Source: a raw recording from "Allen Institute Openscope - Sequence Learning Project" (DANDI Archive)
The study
Head-fixed mice on a running wheel passively watch three 2 s greyscale natural movie clips (A, B, C) while four visual cortical areas are imaged at two depths each, before, during and after training on the fixed sequence A-B-C. It asks whether cortical neurons come to predict a learned sequence, and whether any such prediction is common to several areas.

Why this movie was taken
It is one excerpt of many recordings, not chosen for its content. Awake male mouse 686381 (119 days; Cux2-CreERT2;Camk2a-tTA;Ai93) is in a training session with no earlier one on record, 11 min in, repeats 113-123 of 500. Two-photon imaging of lateromedial visual cortex (LM), 275 µm deep; GCaMP6f in upper-layer excitatory neurons brightens when a cell fires. Left: fluorescence, fixed contrast. Right: same field as dF/F against each pixel's clip median, 0% black to +35% white; flickering speckle is noise. Pixels 1.2 µm; 142 frames over 59.32 s, about 0.42 s apart, each averaging 4 raw frames, so faster events are blurred. Motion-corrected by the authors, cropped, shrunk and smoothed. Clips run back to back: B is on at 0 s, C starts at 0.8 s, A at 2.8 s, B at 4.8 s, then every 2 s in order. Mean running speed is 0 except 6, 5 and 1 cm/s in the 3 s bins from 18, 21 and 24 s.

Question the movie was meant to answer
Which cells, if any, change fluorescence, when, and is there any relation to the clips or running?

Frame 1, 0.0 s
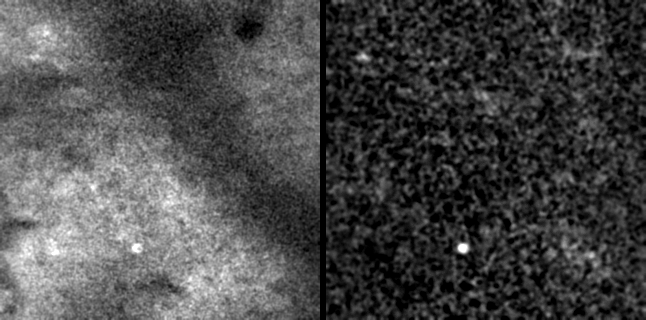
These are upper-layer excitatory neurons in LM, a higher visual area that receives strong input from primary visual cortex. Feedforward input, local recurrent excitation, inhibition and feedback together set when each cell spikes. Spikes open voltage-gated calcium channels, and GCaMP6f binds the incoming calcium and brightens, then fades over several hundred milliseconds as calcium is cleared, so brightness is a lagging report of firing. Other work finds that such neurons respond sparsely and selectively to natural movies. The repeating A-B-C order lets us ask whether a cell follows one clip's content, its place in the sequence or the animal's movement; a brief run later offers a test of the last.

At this moment clip B is playing, the mouse is still and the network is mostly quiet. One soma-sized spot is strongly active, probably a single neuron, exceeding its own clip median by at least 35%. Its rise began before the movie, so this frame cannot tie its firing to B. Fainter patches near two edges of the field may be weak somatic or neuropil activity, but sit close to the noise. The broad dark band crossing the labelled tissue is probably the shadow of an overlying surface vessel, and the dark round gap probably a vessel in cross-section, so cells there are harder to read.

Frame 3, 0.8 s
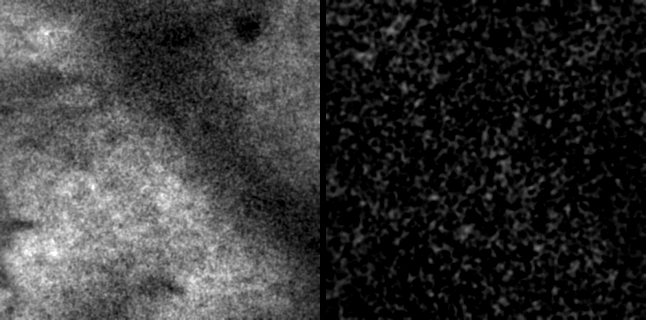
The active neuron has stopped its strong firing and is clearing calcium. Its signal, at or above 35% over its median at the start, falls to a faint residue by 0.4 s and is nearly lost in the noise by 0.8 s. A large drop followed by a weak tail is what pumps and exchangers removing calcium, and GCaMP6f releasing it, would produce after a brief burst; continued strong firing would have held the signal up. The fall happens while B is still playing, so the switch to C did not cause it, and C starts too late for a response to show here.

The rest of the field also dims by about 5%. In absolute terms the loss is as large within the dim vessel shadow as in the brightest tissue, whereas neuropil activity, in the axons and dendrites between somata, should scale with the labelling. Less stray light, for example from the stimulus screen, therefore explains the dimming at least as well as an ebb of neuropil activity. The neuron's much larger, local fall is probably its own. No other cell clearly activates.

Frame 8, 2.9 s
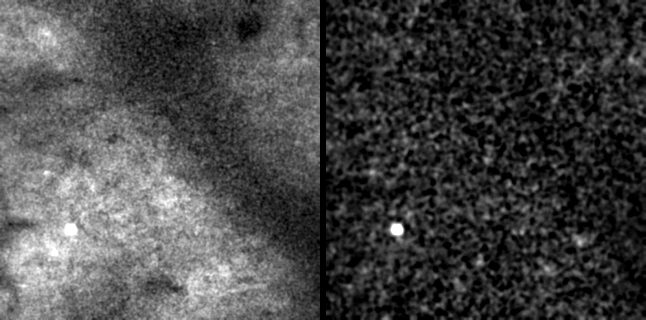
One neuron fires a strong burst at the end of this interval: a soma flat at 2.5 s passes 35% above its median at 2.9 s. A rise within one 0.4 s sample suggests several closely spaced spikes loading the cell with calcium. If so, the signal should fade over the next frames; a single bright sample cannot fully exclude a transient artefact. Clip A began at 2.8 s, so this could be a response to its onset, late firing during C, or spontaneous activity. The averaging blurs that boundary, and the next C-to-A switch, at 8.8 s, will test it.

During C, firing was weak and scattered. Two small sites brightened at 1.7 s and had faded by 2.1 s; one of them is the neuron that was active at 0.0 s, firing again more weakly. Another cell rose at 2.5 s as a faint ring, as expected because GCaMP6f is largely kept out of the nucleus, and left a weak residue at 2.9 s. These cells did not fire together, and the mouse was still, so running explains none of it. Field-wide brightness dipped at 2.1 s and had risen by about 6% at 2.9 s.

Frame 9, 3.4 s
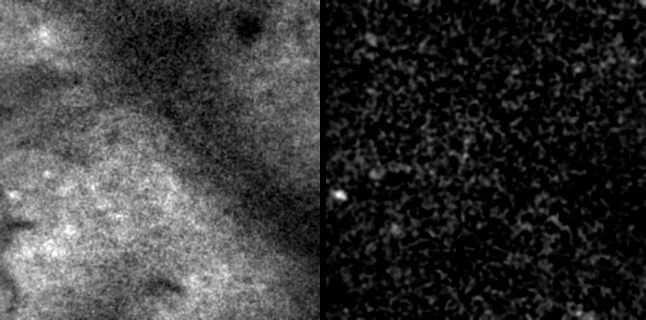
The neuron that burst around the C-to-A switch has largely stopped firing and is clearing calcium: its soma falls from above 35% over its median to a faint, diffuse residue at the same place within 0.4 s. That tail supports a brief calcium transient over a one-frame artefact, and fits a short burst rather than sustained firing through A.

A second neuron, at the edge of the field and silent at 2.9 s, now brightens strongly in both fluorescence and dF/F, though its elongated shape could be a soma only partly in the focal plane. Its spikes probably fell early in A, so image content soon after onset could have driven it, but one pass cannot separate that from spontaneous firing; 8.8 to 9.4 s offers the same content again.

The ring-shaped signal of 2.5 s has gone, as expected if that cell fired only a few spikes. Field-wide brightness drops back by about 4% while the mouse stays still. The second cell therefore brightens against a falling background, which argues that its signal is its own.

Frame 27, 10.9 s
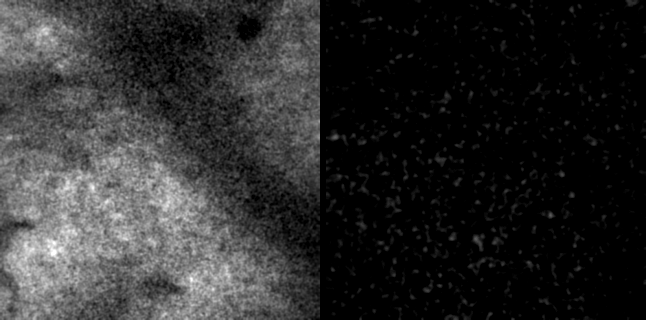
Firing passes among small groups of neurons and gathers around the next C-to-A switch, leaving LM quiet by 10.9 s. One soma flashes midway through A at 4.2 s, and a cell beyond the vessel shadow rises from 4.6 s and peaks at 5.0 s, into B. During B, three sites brighten at 5.9 s, and the neuron that was active at 0.0 s, also in B, fires again at 6.3 s. Another cell flashes at 6.7 s.

Late in C, at 8.4 s, a small cell beside the upper vessel shadow lights up, before A begins. At 8.8 s it is still bright, and several somata in the well-labelled tissue and one beyond the shadow join it. A has only just started, so late-C images or shared network input are likelier drivers than A. The neuron that burst at 2.9 s is not clearly among them, so its firing at the switch is not yet repeatable. One soma of this group stays up and is brightest at 9.7 s, then is lost. The edge neuron is silent from 8.8 to 9.7 s, which weakens an A-locked response.

Field-wide brightness rises in B and again early in C, and is lowest late in A, with the mouse still.

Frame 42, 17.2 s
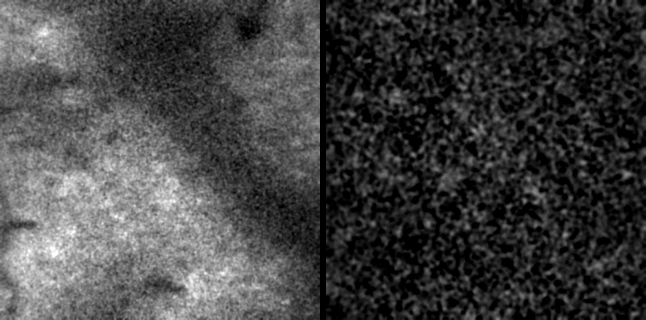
LM repeats part of its last C-to-A activity, while one neuron stays active unusually long. A soma in the bright tissue beside the upper vessel shadow is up by 13.0 s, strongest at 13.9 and 14.3 s and weaker at 15.1 s, and a neighbour joins it at 13.9 s. GCaMP6f would largely fade within a second of one burst, so this cell probably kept firing or fired again through C. Its rise comes only 0.2 s into C, so its first spikes may have fallen late in B.

Around the switch at 14.8 s three known cells brighten: the small shadow-side cell from 8.4 s, a soma from the 8.8 s group, and beside it the neuron that burst at 2.9 s, now as a modest ring. All are up at 14.7 s. The shadow-side cell peaks at 15.1 s, and all have faded by 15.6 s. Recurrence of the same cells at the same stage, with the mouse still, suggests drive from late C or from the switch itself, though averaging blurs which.

By 17.2 s, early in B, field-wide brightness has risen without a clear active soma. A similar rise from 10.5 to 11.8 s was as large inside a vessel lumen as in labelled tissue, so stray light, perhaps from the screen, probably contributes more than neuropil.

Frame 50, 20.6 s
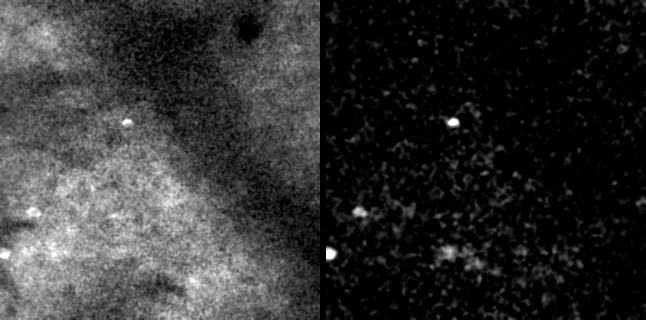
LM moves from scattered firing to a near-synchronous burst of several cells late in C, in the first time bin with running. By 20.6 s three compact sites rise strongly within one 0.4 s sample: one beside the upper vessel shadow and two near the opposite edge, with a weaker cluster. The shadow-side cell is the one that fired at 8.4 and 14.7 s, so this is its third pass in a row at this stage. That ties it to the end of C better than to running. Clip A has hardly begun, so its images are unlikely to be the cause.

Beforehand, at 18.1 s in B, the neuron active in B at 0.0 and 6.3 s fires again, and a cell at the vessel shadow's margin flares. Early in C, at 19.4 and 19.8 s, several cells fire strongly, including one beyond the shadow, and the margin cell returns weakly.

Running may add to the other cells' firing. In other recordings, mouse visual areas contain neurons raised and neurons lowered by running (PMC8967903). But the 3 s bin cannot time the run's onset. Field-wide brightness falls as the cells brighten; the shadow and vessel lumen dim too, so this need not be inhibition.

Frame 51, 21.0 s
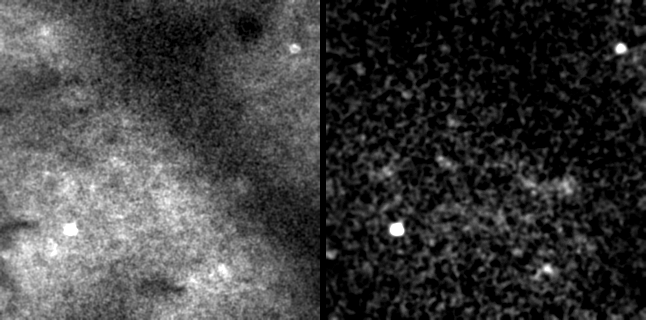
The firing passes to a different set of neurons while the mouse keeps running, so locomotion is not simply holding the late-C group active. The three strong cells have largely stopped: the one beside the vessel shadow and the one at the field edge leave only faint residues, the third is lost in the noise, and the weak cluster has faded. In their place two somata are strongly bright. The large one near the two late-C edge cells is the neuron that burst at 2.9 s and fired modestly around 15 s, so it is active at a C-to-A switch for the third time in four. The other, beyond the vessel shadow and with a dim nucleus, had already fired at 19.8 s and faded, so this is its second burst. A third site brightens less, and the shadow-margin cell of 18.1 s rises weakly.

Clip A began just 0.2 s ago, and visual latency plus averaging leave little time for its images to drive these rises. Repetition makes the end of C or the switch a good candidate for the large soma, while running may have contributed to the others. A slight movement-related focus shift could exaggerate this swap, since several cells change at once, but the main vessel landmarks stay in place.

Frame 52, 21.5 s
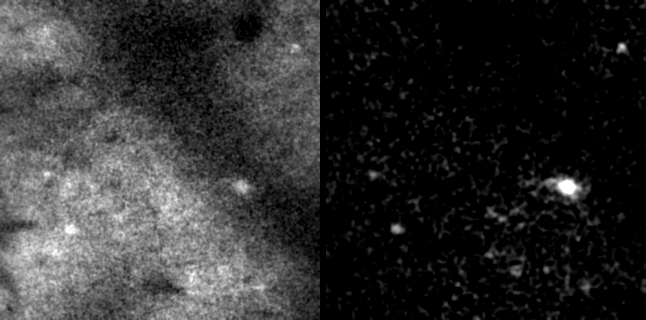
One neuron at the margin of the lower vessel shadow now fires strongly as the previous pair declines. Its soma rises from a weak, diffuse signal at 21.0 s to above 35% over its median, and is plainly brighter in raw fluorescence too, although the shadow's dim baseline inflates the percentage. A fainter halo and short extension to one side could be a dendrite filling with calcium, nearby neuropil or out-of-focus light. The same cell flared at 18.1 s in B and weakly at 19.4 s in C, so it does not belong to A alone.

The large switch neuron and the cell beyond the shadow each fall to roughly half, slower than after the switch neuron's 2.9 s burst, so they may have fired a few further spikes; the third site is nearly lost. Clip A is about 0.6 s old, so its images could have driven the margin cell, but its early weak signal leaves late-C or running-related input possible.

Field-wide brightness drops again. It fell by a similar amount at this stage of A at 9.7 and 15.6 s with the mouse still, so the drop follows the clip rather than the run and says little about inhibition.

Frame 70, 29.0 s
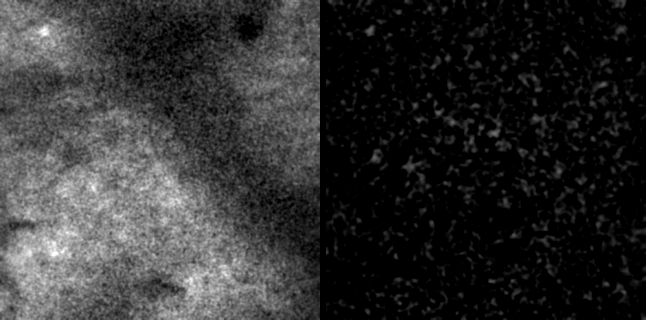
LM keeps firing in bursts while the mouse runs, then falls sparse until one neuron fires alone at the next C-to-A switch. At 21.9 s the shadow-margin cell is still bright, joined by a late-C edge cell, the switch neuron and two others. The margin cell stays weakly up to 23.6 s, longer than clearance of one burst, so it probably fired late spikes. From 23.1 to 24.0 s another set fires in B: two cells beyond the vessel shadow, one far below them, and an edge cell that also fired at this stage of B at 17.7 s. All have faded by 25.2 s.

At 26.9 s, with the wheel almost still, the switch neuron again exceeds 35% over its median, stays bright at 27.3 s and is lost by 27.8 s. It has now fired at four of five C-to-A switches, with and without running, so its activity follows the clips rather than movement. The late-C cell beside the shadow gives only a weak signal at 26.5 s. At 27.8 s, 0.9 s into A, the margin cell is silent, which argues against an A response and leaves running or spontaneous firing.

Field-wide brightness is up in B at 23.6 s and low late in A, so it does not mirror locomotion. By 29.0 s no soma stands clearly out.

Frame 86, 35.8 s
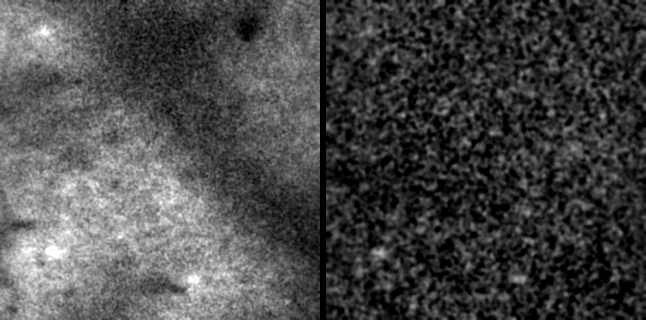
LM stays sparse, but the switch neuron fires again, and the stretch ends in a field-wide rise at 35.8 s. At 32.8 s, as C gives way to A, that soma passes 35% over its median, is as bright at 33.2 s and is gone by 33.7 s. It has now fired at five of six C-to-A switches, here with the mouse still. The first bright sample straddles the boundary, so late-C images, the end of C or A's onset could each drive it. A neighbouring soma that fired at 8.8 and 14.7 s brightens at 32.4 s, but the late-C cell beside the shadow barely rises.

Other cells take turns. A soma faint at 29.0 s peaks midway through B at 29.9 s and has faded by early C. One compact cell fires late in A at 34.5 s and another early in B at 35.3 s. The shadow-margin cell again shows no clear response mid-A.

By 35.8 s, 0.9 s into B, the whole field is about 8% brighter than at 34.5 s, with two somata modestly above it. The rise is nearly as large inside a vessel lumen, which contains no neuropil, as in the brightest tissue. Stray light, probably from the stimulus screen, therefore explains most of it, and shared neuropil input at most a part.

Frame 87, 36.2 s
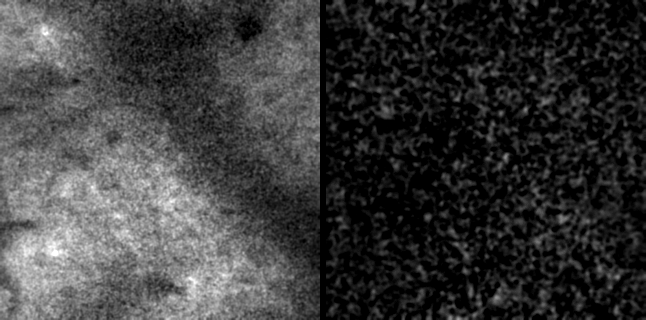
The broad signal rise in LM proves brief. By 36.2 s it has fallen across the field, and the two somata that stood above it are lost in the noise in dF/F and dimmer in raw fluorescence. Both cells had probably fired only a few spikes, whose calcium could largely clear in 0.4 s; a fall in the shared background also removes part of their signal. No other soma clearly takes over, and a faint patch near one edge is too weak to call.

Clip B is still playing, so the switch to C did not end the rise, and B does not sustain it throughout. The mouse is still, so running does not explain the fall. Ebbing neuropil activity could contribute, but the vessel shadow dims as well, and a change in screen light as B's images change fits both the rise and the fall. Blood volume usually changes more slowly. The tissue does not shift and its fine pattern stays as clear as before, so a focus change is not supported.

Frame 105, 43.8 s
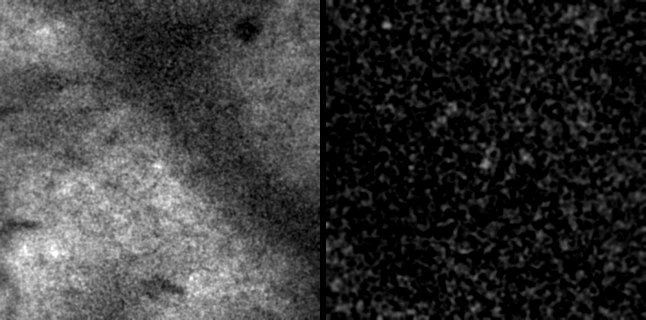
LM goes from near silence to a small group of familiar neurons late in C, then back to sparse firing. The cell beside the upper vessel shadow rises at 38.3 s, 1.4 s into C, and at 38.7 s is bright with three others: a pair in the well-labelled tissue and one beyond the shadow. It is the cell that fired at this stage at 8.4, 14.7 and 20.6 s. One of the pair is the switch neuron, which is brightest at 39.1 s, just into A, its sixth switch in seven; its partner also fired at 8.8 and 14.7 s. All four are lost by 40.0 s, as expected if brief bursts were cleared.

The same members thus return at the same stage with the mouse still, which favours drive from the end of C over running or chance. The shadow-side cell starts well before A, so A's images cannot cause it. C's own late images, the approach of the switch or recurrent excitation remain.

A cell near one corner flashes at 38.3 s, and a different one beyond the shadow is faint at 40.0 s. Field-wide brightness is very low late in A at 40.4 s and high by 42.1 s in B, inside the vessel lumen too. By 43.8 s a small site near the shadow margin is modestly bright, with fainter sites uncertain.

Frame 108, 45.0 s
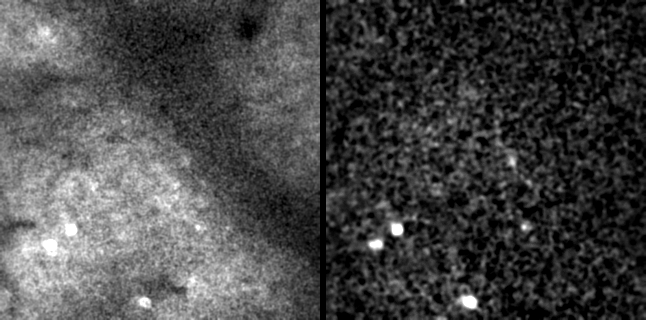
Three neurons in the well-labelled tissue fire almost together around the C-to-A switch. None of them stands out at 44.6 s, yet at 45.0 s two neighbouring somata and a third near the field's lower edge exceed 35% over their medians and are plainly bright in raw fluorescence. One of the neighbours is the switch neuron, now active at seven of eight C-to-A switches; the other fired after the switch at 8.8 s. Two weaker sites near the vessel shadow join them. Such a fast, shared rise suggests brief bursts driven by common input or recurrent excitation, and the still mouse rules out running.

Clip A is only 0.1 s old, so visual latency and frame averaging favour spikes driven by the end of C, though an onset response or sequence-related input remains possible. Repetition makes a clip link reliable for the switch neuron, but not for the lower-edge cell, which had not fired clearly at earlier switches.

Just before, at 44.6 s, the late-C cell beside the upper vessel shadow flashes, 1.7 s into C, at nearly its usual stage, and has largely faded by 45.0 s. Field-wide brightness, low at 44.2 s, then rises by about 5%, and the vessel shadow brightens too.

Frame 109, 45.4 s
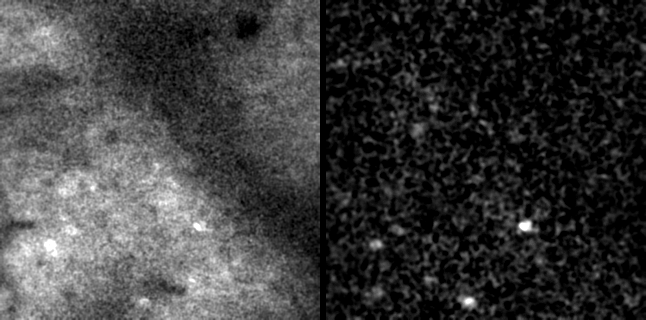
One neuron near the lower vessel shadow now takes over as the group around the C-to-A switch winds down. It was one of the two weaker sites at 45.0 s, and by 45.4 s its soma exceeds 35% over its median and is brighter in raw fluorescence too. The weak start suggests its first spikes came with or just after the group's, with most following during early A. The other weak site is lost.

The three strong cells clear calcium unequally. The switch neuron keeps only a faint residue and its neighbour a modest one, while the lower-edge cell stays fairly bright, perhaps from a larger calcium load or a few late spikes.

Clip A is 0.5 s old, so its early images could have driven the new cell. It is not the shadow-margin cell that fired at 21.5 s, which lay about 70 µm away and is silent here. No earlier pass of A drove this cell clearly, so a reliable A response is not shown. The mouse is still, so running is not required. Field-wide brightness falls again, so this rise is local.

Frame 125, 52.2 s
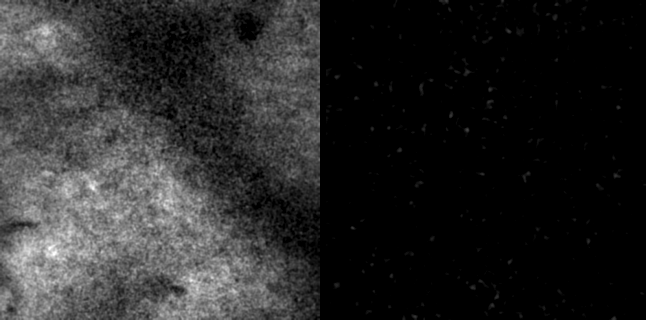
LM falls quiet after the last group, fires single cells through A and B, then a cluster of neighbouring neurons fires at the next C-to-A switch. The neuron near the lower vessel shadow stays bright to 45.9 s and is lost by 46.7 s. At 46.3 s, 1.4 s into A, a soma that fired at the same stage at 4.2 s rises again. At 48.0 s a soma is strongly bright 1.1 s into B, the stage at which it fired at 5.9 s, and it fades by 48.8 s. These pairs hint at clip-specific responses that fail on most passes.

At 50.9 s the switch neuron far exceeds 35% over its median, its eighth C-to-A switch in nine, and an adjacent ring-shaped soma rises strongly, as it did at 8.8, 14.7 and 38.7 s; a third rises weakly. Clip A has just begun, so the end of C, sequence-related input or recurrent excitation fits better than A's images. The mouse is still. The late-C cell beside the shadow does not clearly fire, though a weak site next to it does at 50.5 s.

The switch neuron is still up at 51.3 s, when another soma flashes. By 52.2 s all have cleared and field-wide brightness is at its lowest so far, late in A as in earlier cycles.

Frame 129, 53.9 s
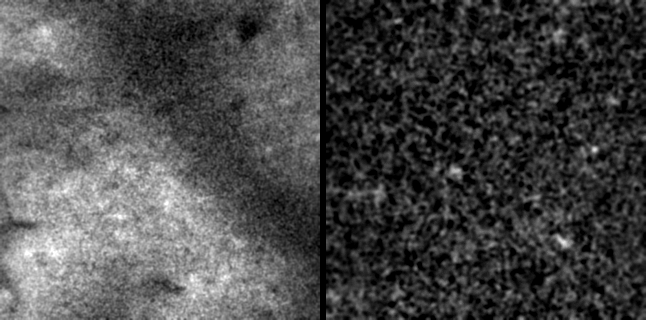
LM moves from near silence to a field-wide rise in signal, with a few neurons firing modestly above it. The rise starts weakly at 53.0 s, just into B, and builds through 53.9 s, 0.9 s into the clip. Three compact sites then stand out: one in the well-labelled tissue, one near the lower vessel shadow and a small one beyond it. None was clear at 53.4 s, so brief spiking probably began within the last sample or two.

Before this, one cell fires alone late in A at 52.6 s, with a short process-like extension, and is lost by 53.0 s.

A rise at this stage has come on nearly every pass of B, with a low late in the preceding A, so it is linked to the clips, and the mouse is still. But it is not mainly neuropil: from 52.2 to 53.9 s the signal climbs about as much inside the vessel lumen and shadow as over half the rise in the brightest tissue, although blood contains no GCaMP6f. Light from the stimulus screen reaching the detector is the likeliest main source. The larger rise in labelled tissue leaves room for a smaller neuropil response. The tissue does not shift sideways.

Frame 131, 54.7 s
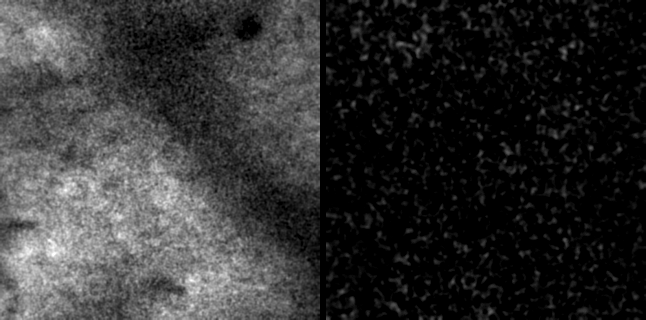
LM falls back to near silence before clip B ends, with the cells going quiet before the shared signal does. All three modestly active neurons are lost in the noise by 54.3 s, while the diffuse signal is only slightly lower. Their loss is therefore not just a falling background: they probably fired a few spikes each, and GCaMP6f faded as that small calcium load was cleared.

The haze then drops steeply across the whole field by 54.7 s, leaving no clear active soma and only weak patches near the upper vessel shadow. Clip C starts at 54.9 s, so the switch did not cause this, and the mouse is still. As at 36.2 s, the rise ends within B. The drop is nearly as large inside the vessel lumen as in the brightest tissue, so it mainly reports less stray light, probably as B's images darken on the screen, rather than neuropil falling silent. The fine tissue pattern is slightly clearer once the haze is gone, so a small focus change cannot be fully excluded.

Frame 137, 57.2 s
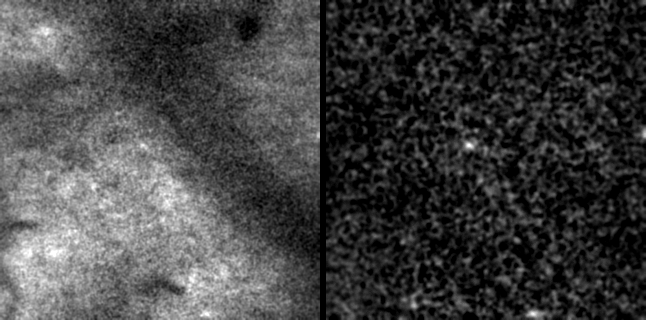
LM goes from scattered firing in C to a small, spread-out group of active neurons early in A, without the neuron that usually fires at this switch. That switch neuron, active at eight of the previous nine C-to-A switches, stays at baseline from 56.4 to 57.6 s, its first clear miss since 8.8 s. Its ring-shaped partner gives at most a weak signal at 56.8 s, and the late-C cell beside the shadow is silent too. The same images can thus fail to drive these cells, perhaps because network or arousal state varies, even with the mouse still.

By 57.2 s, 0.3 s into A, three compact sites are bright in both fluorescence and dF/F: a small one near the vessel shadow's margin and one at each of two field edges. The shadow-margin site was not clear at 56.8 s, so its spikes probably fell around or just after the switch; A's onset images could contribute, but late-C input remains possible. One edge site had flashed at 56.0 s and faded by 56.4 s, suggesting two bursts.

During C, a weak site appears at 55.1 s and fades. At 56.4 s others brighten, leaving only residues at 56.8 s. Field-wide brightness rises at 55.1 s in C and again at 57.2 s in A.

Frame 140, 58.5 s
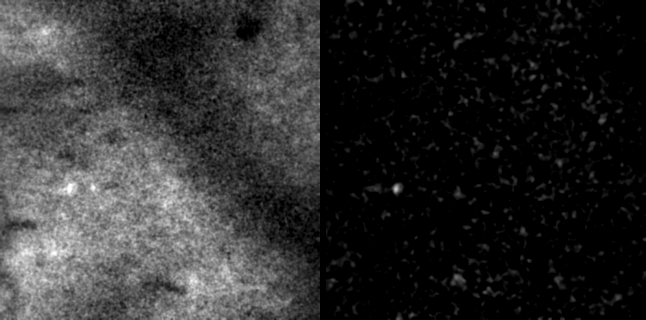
LM returns from the spread-out early-A group to near silence, then a single neuron fires late in A. At 57.6 s the two edge sites are lost and the shadow-margin cell keeps only a faint residue, gone by 58.1 s, as expected if small calcium loads from brief bursts were cleared. By 58.5 s, 1.6 s into A, one compact soma in the well-labelled tissue stands out in both fluorescence and dF/F, with a faint patch beside it that could be a process or neuropil. It was not clear in dF/F at 58.1 s, so its spikes probably fell in late A.

A lone cell with a similar extension fired at almost this stage one cycle earlier, at 52.6 s, but it lay about 100 µm away, so it is a different neuron. Neither cell fired clearly late in A before, so a late-A response gains no support. Field-wide brightness falls, again low late in A as at 46.7 and 52.2 s. The vessel shadow and lumen dim as well, so less screen light is a likelier main cause than ebbing neuropil. The mouse is still.

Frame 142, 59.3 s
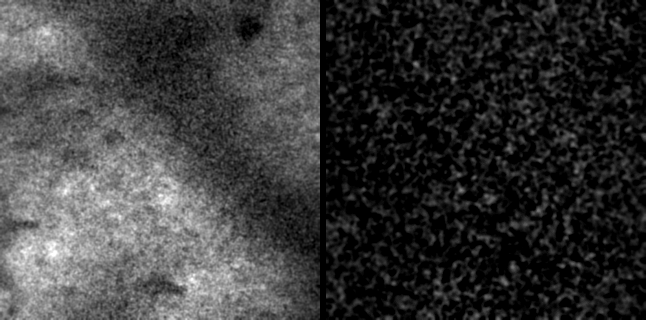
LM ends the movie with no neuron clearly firing, while a weak shared signal builds across the field. The lone late-A neuron is lost in the noise by 58.9 s, so it probably fired only a few spikes and cleared a small calcium load. Two small sites near the lower vessel shadow brighten modestly at 58.9 s and are gone by 59.3 s. Clip B is only starting when they appear, so late A or spontaneous spiking fits better than its images.

The haze starts rising by 58.9 s and strengthens by 59.3 s, much as it did one cycle earlier. The vessel shadow and lumen brighten by about as much as the brightest tissue, so screen light is the likelier source, with the mouse still.

Across the minute most cells fire briefly, sparsely and unreliably, but not all. One neuron fired around eight of ten C-to-A switches, whether or not the mouse ran; a cell beside the vessel shadow fired late in C on five passes and weakly on another; and the neuron active at the start fired mainly in the middle of B. These are links to the clips. By themselves they do not show prediction, because a response to C's last images would look the same in a fixed order.

